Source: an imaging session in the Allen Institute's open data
# Strong gratings quieten most inhibitory cells in the visual cortex of a running mouse

Six minutes into this session the mouse settled into a run, and it kept going for the remaining 56 minutes, covering about half a kilometre. Throughout that run, most of the inhibitory neurons imaged in the upper layers of its primary visual cortex were busiest when there was little or nothing to see. A blank screen kept them active, and a faint pattern lifted about half of them a little further. A bold moving pattern suppressed nearly four in five.

Only about one cell in eight was driven by the bold patterns. It is tempting to conclude that these few inhibit all the others, and for slow patterns that account is plausible. But when the pattern moved fast, the driven cells lost half their response while the suppression of the rest grew deeper. More than a seesaw between two kinds of interneuron seems to be at work.

## The circuit and the experiment

Cortical inhibitory neurons come in several families. Parvalbumin (PV) cells inhibit the cell bodies of excitatory neurons, and somatostatin (SST) cells inhibit their dendrites. VIP cells and SST cells inhibit each other. Layer 1, at the surface, holds further types, many marked by the gene Ndnf. Because so much inhibition lands on other inhibitory cells, a stimulus can raise one kind of inhibition while removing another.

In this five-month-old female mouse, the calcium indicator jGCaMP8s was targeted to inhibitory neurons of all families. Eight planes, each 400 µm across, were imaged about nine times a second at depths from 42 to 346 µm, roughly from layer 1 to the top of layer 4. They held 541 usable cells. The cells' molecular identities are not known here, so every assignment to a family below is a guess.

The mouse watched passively, with no task. It saw 1,092 drifting stripe patterns, or gratings, in eight directions. Each lasted two seconds and was followed by one second of grey. In two blocks the contrast varied from 5% to 80% while the stripes drifted at one cycle per second (1 Hz). In two others the contrast stayed at 80% and the drift rate varied from 1 to 15 Hz. Occasionally a grating was skipped, leaving a blank trial, and six minutes of grey divided the session in half. The logged stimulus times ran 20 seconds ahead of the cells' responses in all four blocks and have been shifted to match.

Below, "strong" means 80% contrast, "faint" means 5%, "slow" means 1 Hz and "fast" means 4 to 15 Hz. Activity is given in points, each a 1% rise in fluorescence above a cell's baseline (% ΔF/F in the figures). Responses refer to the last second of a grating, during the long run.

## Most inhibitory cells are suppressed by strong gratings

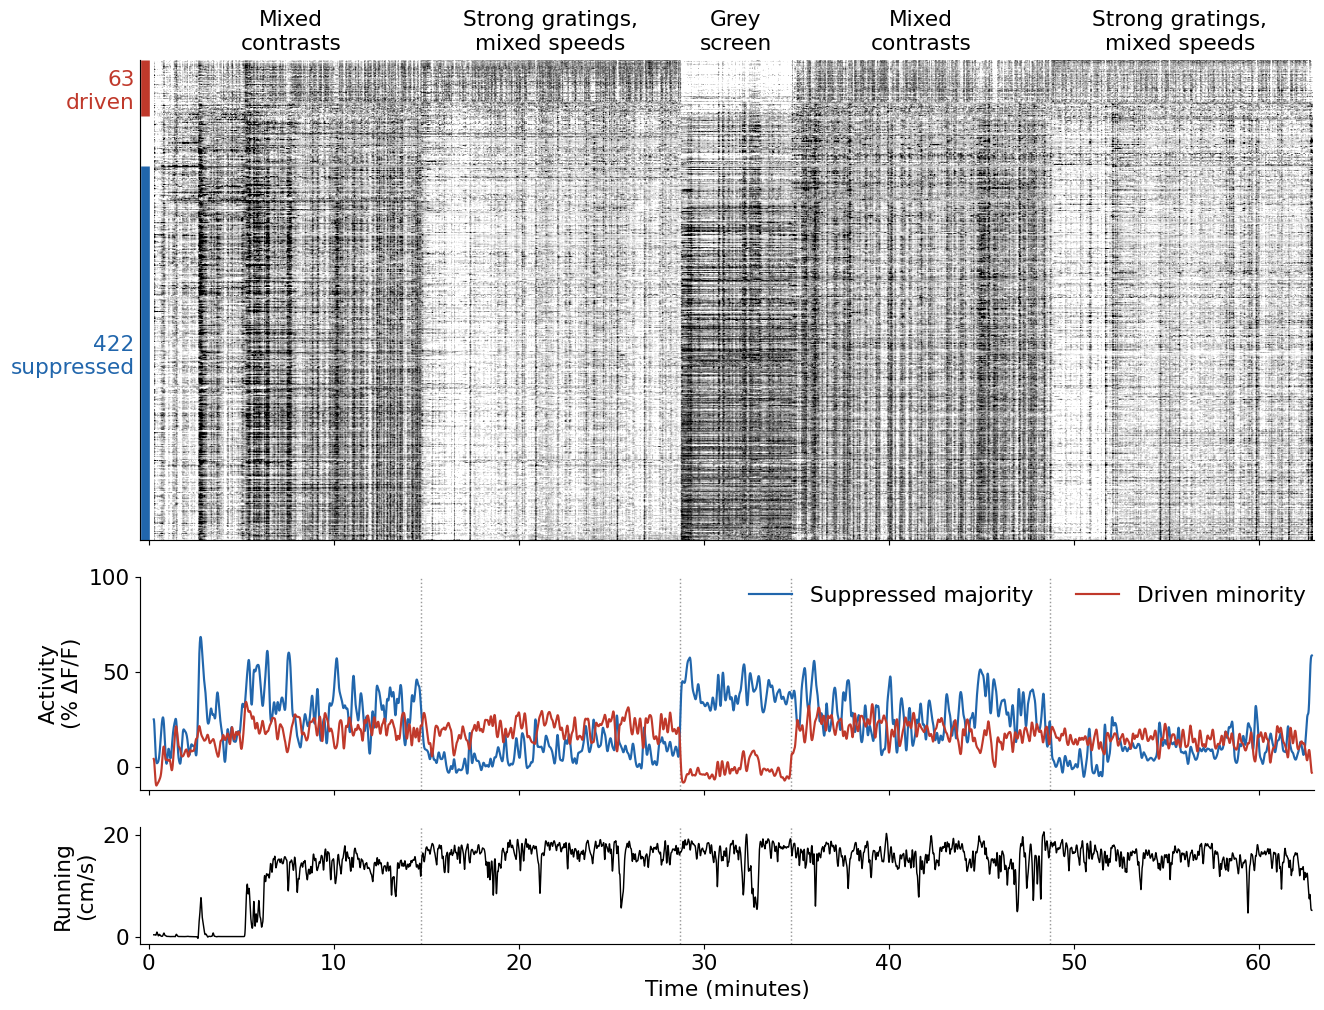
Each row of the upper panel is one cell, and darker means more active. Compared with blank trials, strong gratings suppressed 422 cells (78%) and drove 63 (12%). I will call these the majority and the minority. The majority averaged 39 points during the long grey period and 9 points across the blocks of strong gratings. Its activity on grey was sustained, still standing at 37 points in the sixth minute. The minority fell quiet for those same six minutes.

The division was stable: although the focus drifted by about 10 µm, 95% of all cells responded with the same sign in both halves of the session. Running does not explain it, since the mouse averaged 15.9 cm/s during both strong gratings and blanks. Nor does the glow of the surrounding axons and dendrites, the neuropil. With none of that glow subtracted, 88% of cells were suppressed, and with all of it subtracted, 64% were. Shuffled trials never yielded more than five suppressed cells.

Suppression of some interneurons is well known. High-contrast gratings push VIP cells below baseline while exciting SST cells (Millman et al., 2020, eLife). In auditory cortex, SST cells suppress layer 1 Ndnf cells more as sounds get louder (Abs et al., 2018, Neuron). The minority here may therefore include SST cells, and the majority their targets.

The size of the majority is the surprise. In a study that identified cells by their genes, responsive PV and SST cells were almost all excited by brief gratings (Bugeon et al., 2022, Nature), and these are two large families. Either they are underrepresented among the cells visible here, or long gratings during sustained running suppress many of them too.

## Faint gratings excite both groups

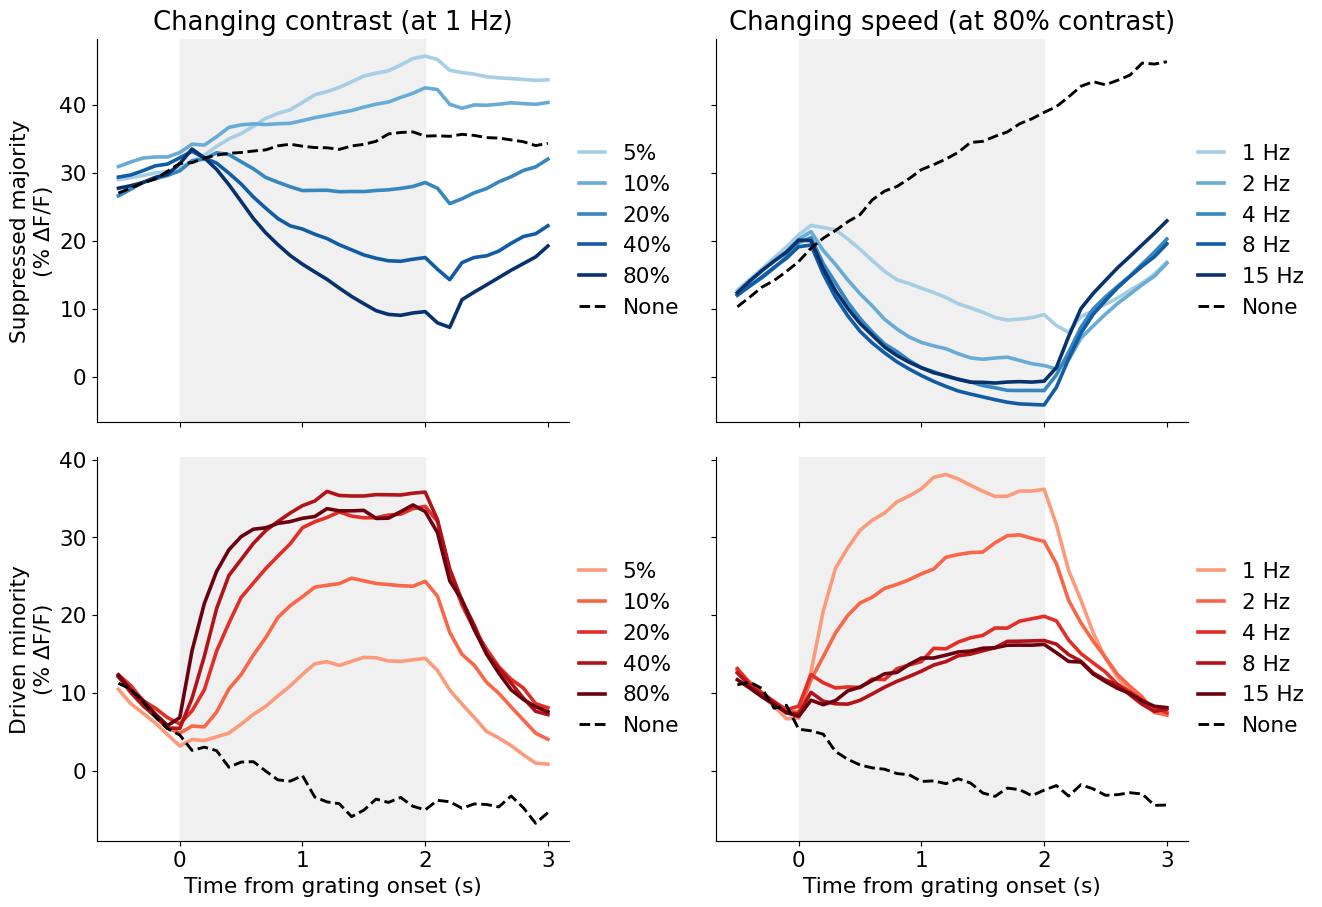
At 5% contrast, 275 cells (51%) were more active than on blank trials and only 17 were less so. The excited cells included 188 that strong gratings suppressed, so about a third of all cells reversed their response as contrast rose. The majority stood at 35 points on blank trials, and at 44, 40, 28, 19 and 12 points for contrasts of 5, 10, 20, 40 and 80%. Its typical member crossed from excitation to suppression at about 14% contrast. The lift at 5% built slowly through the whole two seconds, and it was modest. Half the majority rose above their level on prolonged grey, and a quarter stayed below it.

Faint gratings also excited 50 of the 63 minority cells. That group rose from −3 points on blanks to 14 points at 5% contrast and 33 points at 20%. Its average then levelled off, but only because some cells kept climbing up to 80% while others fell back, about 19 of each. Higher contrast also made the group quicker. It reached half its response in about 0.7 seconds at 5% contrast and about 0.2 seconds at 80%.

The likely mechanism is that weak input excites cells of both groups, and suppression takes over only once the minority is well recruited. Millman and colleagues found a similar change of regime near 20% contrast, although their SST cells, unlike this minority, responded only at high contrast.

Near the crossover, the two groups also favoured opposite directions of motion. At 10–20% contrast, one direction lifted the majority 10 points above its average for all directions, and the reverse direction lifted the minority 9 points above its own. Both preferences recurred in each half of the session. VIP cells are known to favour front-to-back motion at low contrast. The simplest reading of the stimulus log makes this majority's preference back-to-front instead, but the true directions on the screen could not be confirmed.

## Fast gratings pull both groups down

If the minority alone held the majority down, a weaker minority should release it. Speeding up the grating had the opposite effect. From 1 Hz to 8 Hz, the minority fell from 36 to 15 points, losing about half its response above blank, or a third with all neuropil subtracted. The majority fell as well, from 10 to −3 points. Both blocks of strong gratings showed this pattern.

Across the whole population, 424 cells were less active during fast gratings than slow ones, and only 33 were more active. The share of cells suppressed below their blank level rose from 66% with slow gratings to 82% with fast ones. Even the minority cells that kept climbing with contrast, and so could account for the deepening suppression there, fell from 42 to 16 points between 1 and 8 Hz.

There are two reasonable explanations. The extra inhibition may come from a few specialists. About ten minority cells did prefer fast gratings, and there could be more below the imaged depth. Alternatively, fast gratings may remove excitation. If the running mouse's cortex keeps its interneurons active through local excitatory cells, and fast stripes reduce the firing of those cells, both groups would sink together. I favour the second explanation because the decline is so widespread. It remains a guess, because excitatory cells were not recorded.

## Recovery starts later after slow gratings

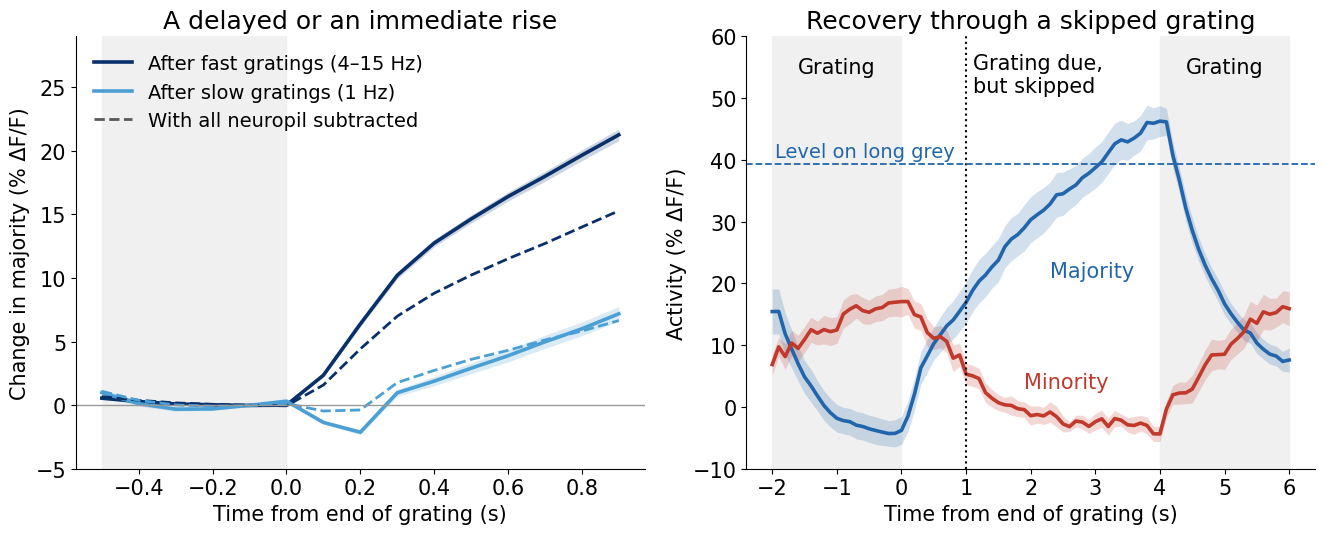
A cell that is simply being inhibited should start to recover when the stimulus ends. After fast gratings the majority did so, gaining 6 points within 0.2 seconds. Of its 422 cells, about 380 rose and almost none fell.

After slow, strong gratings it did not begin to rise for about 0.2 seconds. In that interval its fluorescence dipped by 2 points, with 224 cells falling and 25 rising. Much of this dip may belong to the neuropil, which dimmed at the same moment, as the minority fell steeply. Subtracting all the neuropil shrank the average dip to under half a point, but left both the delay and the prompt rise after fast gratings. About a hundred cells still dipped, including 45% of the majority in the two deepest planes and only 10% in the three upper ones.

A final burst from the minority does not seem to be responsible, since only two of its cells rose at that moment. The delay may simply reflect the minority's greater activity after slow gratings, which takes time to fade. For the deeper cells that dip, one guess is that a slow grating delivers excitation and inhibition together, and the excitation ends first. Only recordings of synaptic currents could confirm that.

## Recovery takes seconds and resembles anticipation

Strong gratings pulled the majority down quickly, with a time constant of about half a second for fast ones. The way back was much slower. On 13 occasions in the strong-grating blocks a grating was skipped, leaving four seconds of grey. The majority climbed throughout, from −4 points to 17 after one second, about 30 after two and 46 after four. The time constant was roughly three seconds, with a plausible range of two to six. The cells passed their level on prolonged grey after three seconds and kept rising, which suggests a modest rebound. The ordinary one-second gap in these blocks was far too short for recovery, and each new grating caught them on the way up.

Activity that climbs until the next stimulus can look like a prediction. VIP cells ramp in this way when familiar images are omitted in trained mice (Garrett et al., 2020, eLife). Here, though, the cells took no visible notice of the moment when the grating was due. They rose at 13 points per second just before it and 14 just after. In the mixed-contrast blocks, which had the same rhythm but left the cells less suppressed, a skipped grating produced a climb of only 6 points, against 31 over the same interval in the strong blocks.

The ramp is thus best read as recovery and rebound from the preceding gratings. A recent study of passively viewing mice also traced such ramps to recovery (Huang et al., 2026, Science Advances). The minority's own activity faded over one to two seconds, so lingering inhibition may set part of the pace. Slow accumulation of calcium probably contributes too, so firing may return sooner than fluorescence does.

## Sensitivity to faint gratings peaks in the middle depths

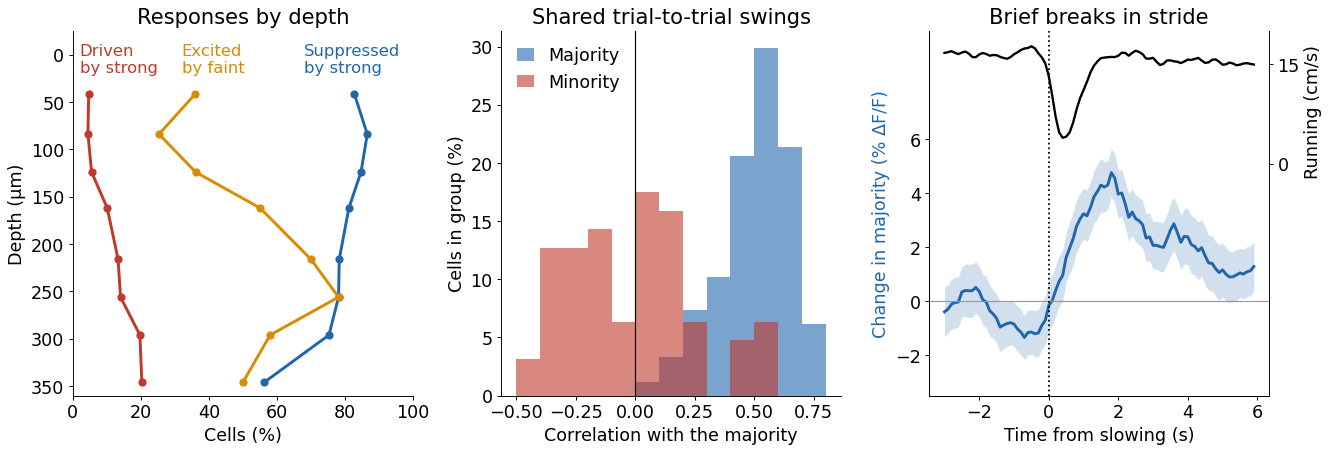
Suppressed cells outnumbered driven ones in every plane, but the mixture changed with depth. Driven cells made up 5% of the population at 42–124 µm and 20% at 296–346 µm. This fits the guess that they are SST or PV cells, which are scarce near the surface.

Excitation by faint gratings followed a different profile. It reached 33% of cells in the three upper planes, 74% at 216–256 µm and 54% in the two deepest planes. Among majority cells, the lift at 216–256 µm was 17 points, and this peak appeared in both halves of the session. Near the surface it was 5 points, which only brought those cells to their level on prolonged grey. Superficial majority cells also gave way to suppression sooner, at around 9% contrast, compared with 19% for those at 256 µm and below. That difference in threshold shrank considerably under other neuropil corrections, whereas the excess of faint-excited cells at middle depths over shallow ones survived.

The majority is therefore probably several cell types sharing one fate at high contrast. Its members in lower layer 2/3 may receive more of the feedforward excitation rising from layer 4, while those near the surface may depend more on signals of arousal. All of this comes from one column of cortex, with one plane at each depth.

## The majority fluctuates as one body

Identical gratings did not produce identical responses, and the majority's departures from its average were widely shared. With the stimulus, recent stimuli and running speed accounted for, pairs of majority cells in different planes had a mean correlation of 0.26. Minority pairs averaged about 0.1, and shuffled pairs zero. A single common fluctuation carried a quarter of the population's trial-to-trial variance, and every majority cell moved with it in the same direction.

This coupling spanned the column. It fell only from 0.29 between neighbouring planes to 0.21 between planes more than 200 µm apart, which rules out the same cells being seen twice. It was about as strong on the grey screen, and it remained at 0.17 with all neuropil subtracted. Running speed explained only about 2% of a typical cell's trial-to-trial variance. A broadcast signal such as acetylcholine could produce this pattern, as could shared input from local excitatory cells. Pupil size was unavailable, so changes in arousal within the run remain a good candidate.

On average the minority was unrelated to the majority's swings, with a pairwise correlation of −0.01. That average hid a split. Twenty-seven minority cells moved against the majority and 21 moved with it, taking a correlation of 0.1 in either direction as the boundary. The opposition was a lasting trait. All 22 cells that showed it in the first half of the session were still opposed in the second, with a median correlation of −0.32. Their number depends on the neuropil correction, ranging from 10 to 42.

These opposed cells are candidates for an inhibitory rivalry with the majority, although opposite reactions to arousal would look the same. They too faded when suppression was deepest, keeping a median 30% of their slow-grating response during fast gratings. The other minority cells kept 69%, but that gap closed when the opposed cells were picked with all or none of the neuropil subtracted.

## Breaking stride raises activity

Running generally raises the activity of many interneurons, and the opening minutes agree with that. While the mouse sat still, gratings of 40–80% contrast lowered the majority by 6 points from a preceding level of 17. Later in the same block, with the mouse running, they lowered it by 14 from a level of 32. Suppression therefore does not require running, although running may supply more activity to suppress. The mouse rested only at the start, when fluorescence was also drifting, so this comparison is weak.

Within the long run, the cells did not behave like a speedometer. In 78 sharp breaks of stride the mouse slowed, on average from 16 to 4 cm/s, and regained its pace within a second and a half. Activity began to climb during the slowing and kept climbing afterwards. Beyond what the gratings predicted, 211 cells rose and one fell. The majority gained about 4 points and the minority about 2. None of 2,000 sets of shifted event times gave as large a change in the majority.

Hardly any cell changed in the second before the slowing, and a slight dip in the majority's average was within chance. The rise peaked 1.8 seconds after slowing began, when the mouse was already back at speed. Its persistence and uniform sign argue against simple movement of the brain under the microscope. The cells may be registering a brief jolt of arousal, or the effort of starting again.

## What this column suggests

In this one mouse, the ordinary condition of most visible inhibitory cells during running was sustained, jointly fluctuating activity. Faint patterns added to it, chiefly at middle depths. Strong patterns removed it within about a second, and it took about three seconds to return. A smaller and deeper set of cells became active in its place, chiefly for slow motion.

If the minority are SST cells and the majority includes VIP and layer 1 cells, a strong stimulus hands control of the excitatory cells' dendrites from one source of inhibition to another. Fast motion is the case that this account leaves unexplained, because both sets of cells decline together. Recording the excitatory cells during those same fast gratings would show whether they are being released from inhibition or are falling quiet along with it.

